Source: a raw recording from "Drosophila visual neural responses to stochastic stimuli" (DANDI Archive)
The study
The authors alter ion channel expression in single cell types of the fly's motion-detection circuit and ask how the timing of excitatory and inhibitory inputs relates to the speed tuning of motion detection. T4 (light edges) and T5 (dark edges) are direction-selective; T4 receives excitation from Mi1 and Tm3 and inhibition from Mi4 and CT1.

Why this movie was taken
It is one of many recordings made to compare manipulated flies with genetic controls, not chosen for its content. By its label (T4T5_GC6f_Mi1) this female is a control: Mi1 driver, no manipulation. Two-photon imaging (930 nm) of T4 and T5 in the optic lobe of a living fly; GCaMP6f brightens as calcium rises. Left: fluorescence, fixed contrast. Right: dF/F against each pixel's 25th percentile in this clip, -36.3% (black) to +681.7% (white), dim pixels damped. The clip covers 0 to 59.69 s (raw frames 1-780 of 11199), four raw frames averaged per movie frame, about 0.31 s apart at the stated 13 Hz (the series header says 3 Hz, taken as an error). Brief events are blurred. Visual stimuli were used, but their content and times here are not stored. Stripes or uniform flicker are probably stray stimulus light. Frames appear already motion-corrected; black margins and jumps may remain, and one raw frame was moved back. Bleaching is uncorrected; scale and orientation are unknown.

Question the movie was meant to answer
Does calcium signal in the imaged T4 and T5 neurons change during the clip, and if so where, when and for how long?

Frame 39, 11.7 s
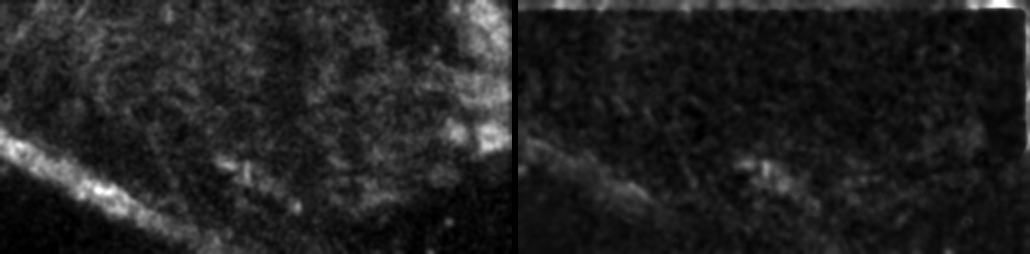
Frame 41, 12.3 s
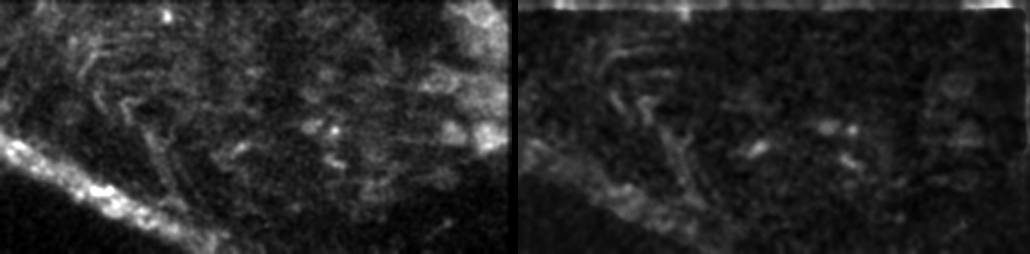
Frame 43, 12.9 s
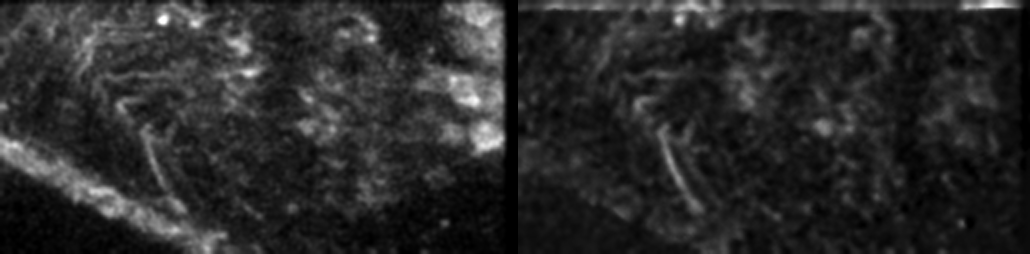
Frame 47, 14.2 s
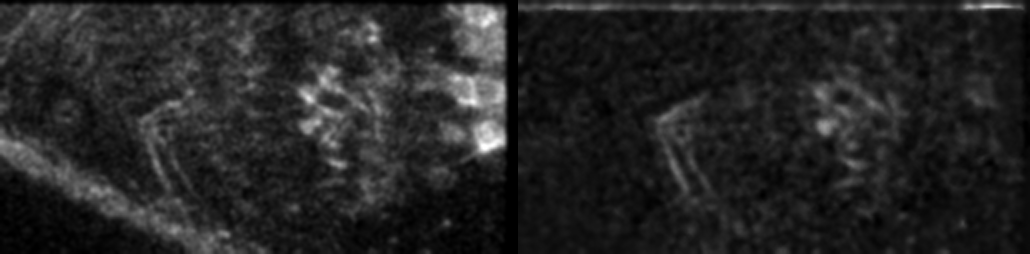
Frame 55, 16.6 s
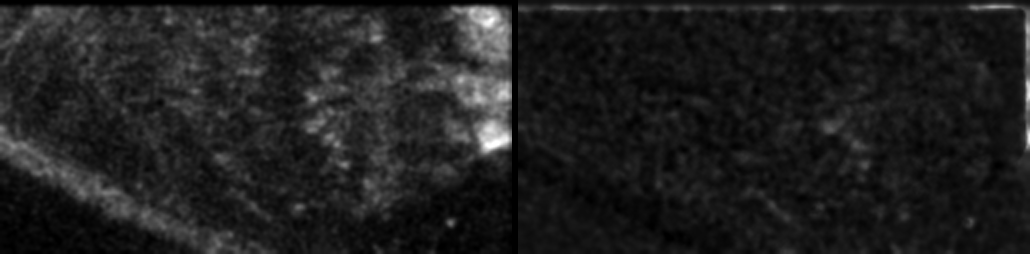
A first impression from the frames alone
A T4/T5 cell body may carry its own calcium transient, which the notes put down to tissue slip. Seen: in the close-ups this profile is much brighter at 12.9 to 15.1 s, with a bright rim and a dimmer centre at 14.2 s. It fades by 16.6 to 18.5 s, about when the third-layer boutons and paired axons fade, and dF/F is weakly raised there. The paired cell bodies below it change at 12.9 s too, but they then keep their new appearance, so a single slip does not explain a fade about 3 s later. At 34.2 s one side of the same profile looks slightly brighter again during another response. Inference: calcium rose in the cytoplasm around a nucleus with little indicator. My notes said the cell bodies were unchanged, which was probably too strong. A second, slower depth drift remains possible.

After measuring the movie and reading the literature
One motion neuron's cell body brightens with activity
As activity swept through a fly's motion-detecting neurons, one cell body among seven measured brightened by about 86% and faded over roughly four seconds, most likely from a calcium rise and not from the image slipping.

What could not be tested comes first. Raw unaveraged frames, later sweeps, stimulus times and a true depth measure were not available, and the source paper could not be opened.

T4 and T5 neurons signal through axon terminals in the lobula plate; their cell bodies lie at the edge. The question was whether one cell body carried a calcium rise or only appeared to as the tissue slipped.

One of seven profiles measured in the cluster brightens strongly. A ring around a dim centre appears at frame 43, peaks at 44, halves by 52 and is almost gone by 60. The rise is about 86%, 15-18 times the residual noise at its height. It starts one to two frames after the axons and layer-3 terminals and fades with the terminals. A weaker rise comes with another response at frames 112-115, but not with two weaker axon and terminal rises near 82 and 152. A profile to the left rises slightly earlier. Other neighbours change by up to about 3 noise units during the event, so they are not perfectly flat.

The slip concern was fair: a 2-4 pixel sideways displacement accompanies both events. Yet frames with matching displacement have a dim target, and the signal outlasts the displacement. At the very peak only two to four matching frames exist. The cluster also changes appearance at onset, which suggests a depth change. Frames 95 and 101-103 pass through the same appearance with a dim target, but the index is a proxy and rests on few frames.

Processing cannot readily make this. Averaging four frames blurs timing to about 0.3 s and smears edges, but does not keep one outline bright for twelve frames; the effect is in the fluorescence panel, not only in dF/F. The 86% comes from an 8-bit, gamma-adjusted picture and is approximate. A single optical plane leaves overlap from above or below possible.

In another fly, one of five movies opened, one cell-body-sized spot brightens at frame 109 (187 against a median of 67), with a 4-pixel displacement in that frame. A second spot there failed its control.

Best explanation: activity-linked calcium in one T4 or T5 soma. That part is inferred from brightness. How calcium gets there, which axon belongs to the cell, and its type are untested. The nuclear detail is not supported by numbers: rim and centre change by nearly the same fraction.

The nearest opened paper plots cell-body calcium in optic-lobe C2/C3 cells (PMC13211874), and T5 somata are known to depolarise to visual stimuli (PMC6917495). What remains is one T4/T5 example: expected biology, and a caution against dismissing soma brightening as motion.

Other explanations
1. Lateral slip or registration jump (about 3%). For: a sideways displacement accompanies both main events and the rec_15982169 event. Against: frames 82-83, 92, 138-139 with similar offset give 71-82, and the signal stays at 112-131 at frames 50-54 with offset within 0.7 px.
2. Depth change bringing a brighter cell into plane (about 6%). For: the rest of the cluster changes appearance across frames 41-47 and stays changed; the pattern inside the target at peak matches the earlier quiet pattern less (0.79) than the two quiet patterns match each other (0.91), which a calcium rise or another plane could both give. Against: frames 95, 101-103 with the same intermediate look have a dim target, and most of the fade occurs with the cluster stable at about 0.98. The index is only a proxy and includes a cell that was itself dimming.
3. A neurite or another cell over or under the soma (about 2%). For: the left profile rises first. Against: the rise follows the closed soma outline.
4. Stray light (<1%): confined to one profile.

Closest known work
Nearest opened: PMC13211874 (passages): a caption plots calcium responses of fly optic-lobe C2 and C3 neurons, including cell bodies, to full-field flashes. Same: visually evoked cell-body calcium in the optic lobe. Differs: other cell types. What is left as new is only one such event in a T4/T5 cell body, coinciding with a terminal sweep.
PMC6917495 (passages): visual depolarisation recorded at T5 somata. Same compartment and cell type; voltage, not calcium.
PMC5960692 (passages): GCaMP signals in olfactory projection-neuron and Kenyon-cell somata, outlasting odour. Same kind of signal, other system.
PMC13643278 (passages): ion-channel locations in T4/T5; no somatic calcium recording in the passages read.
PMC5582866, PMC5047565, PMC7069908, PMC8371135 (opened by word search): nothing on cell-body calcium in what was returned. Papers outside the open collection were not searched.

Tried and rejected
Offset explanation: rejected with matched frames, few at the peak. Plane change: rejected provisionally. Lower-left cell's bright phase at frames 8-24: coincides with a 3-6 px slip, not claimed. Right neighbour's rise at 120-131: lies beside the moving edge, not claimed. Second spot in rec_15982169: dropped. In rec_15982169 a terminal box (98th percentile) peaked at frame 117, not with the soma spot at 109; activity moving elsewhere at 108-112 is visible in the difference images only. Automated event search flagged mainly terminals, edges and moved frames.

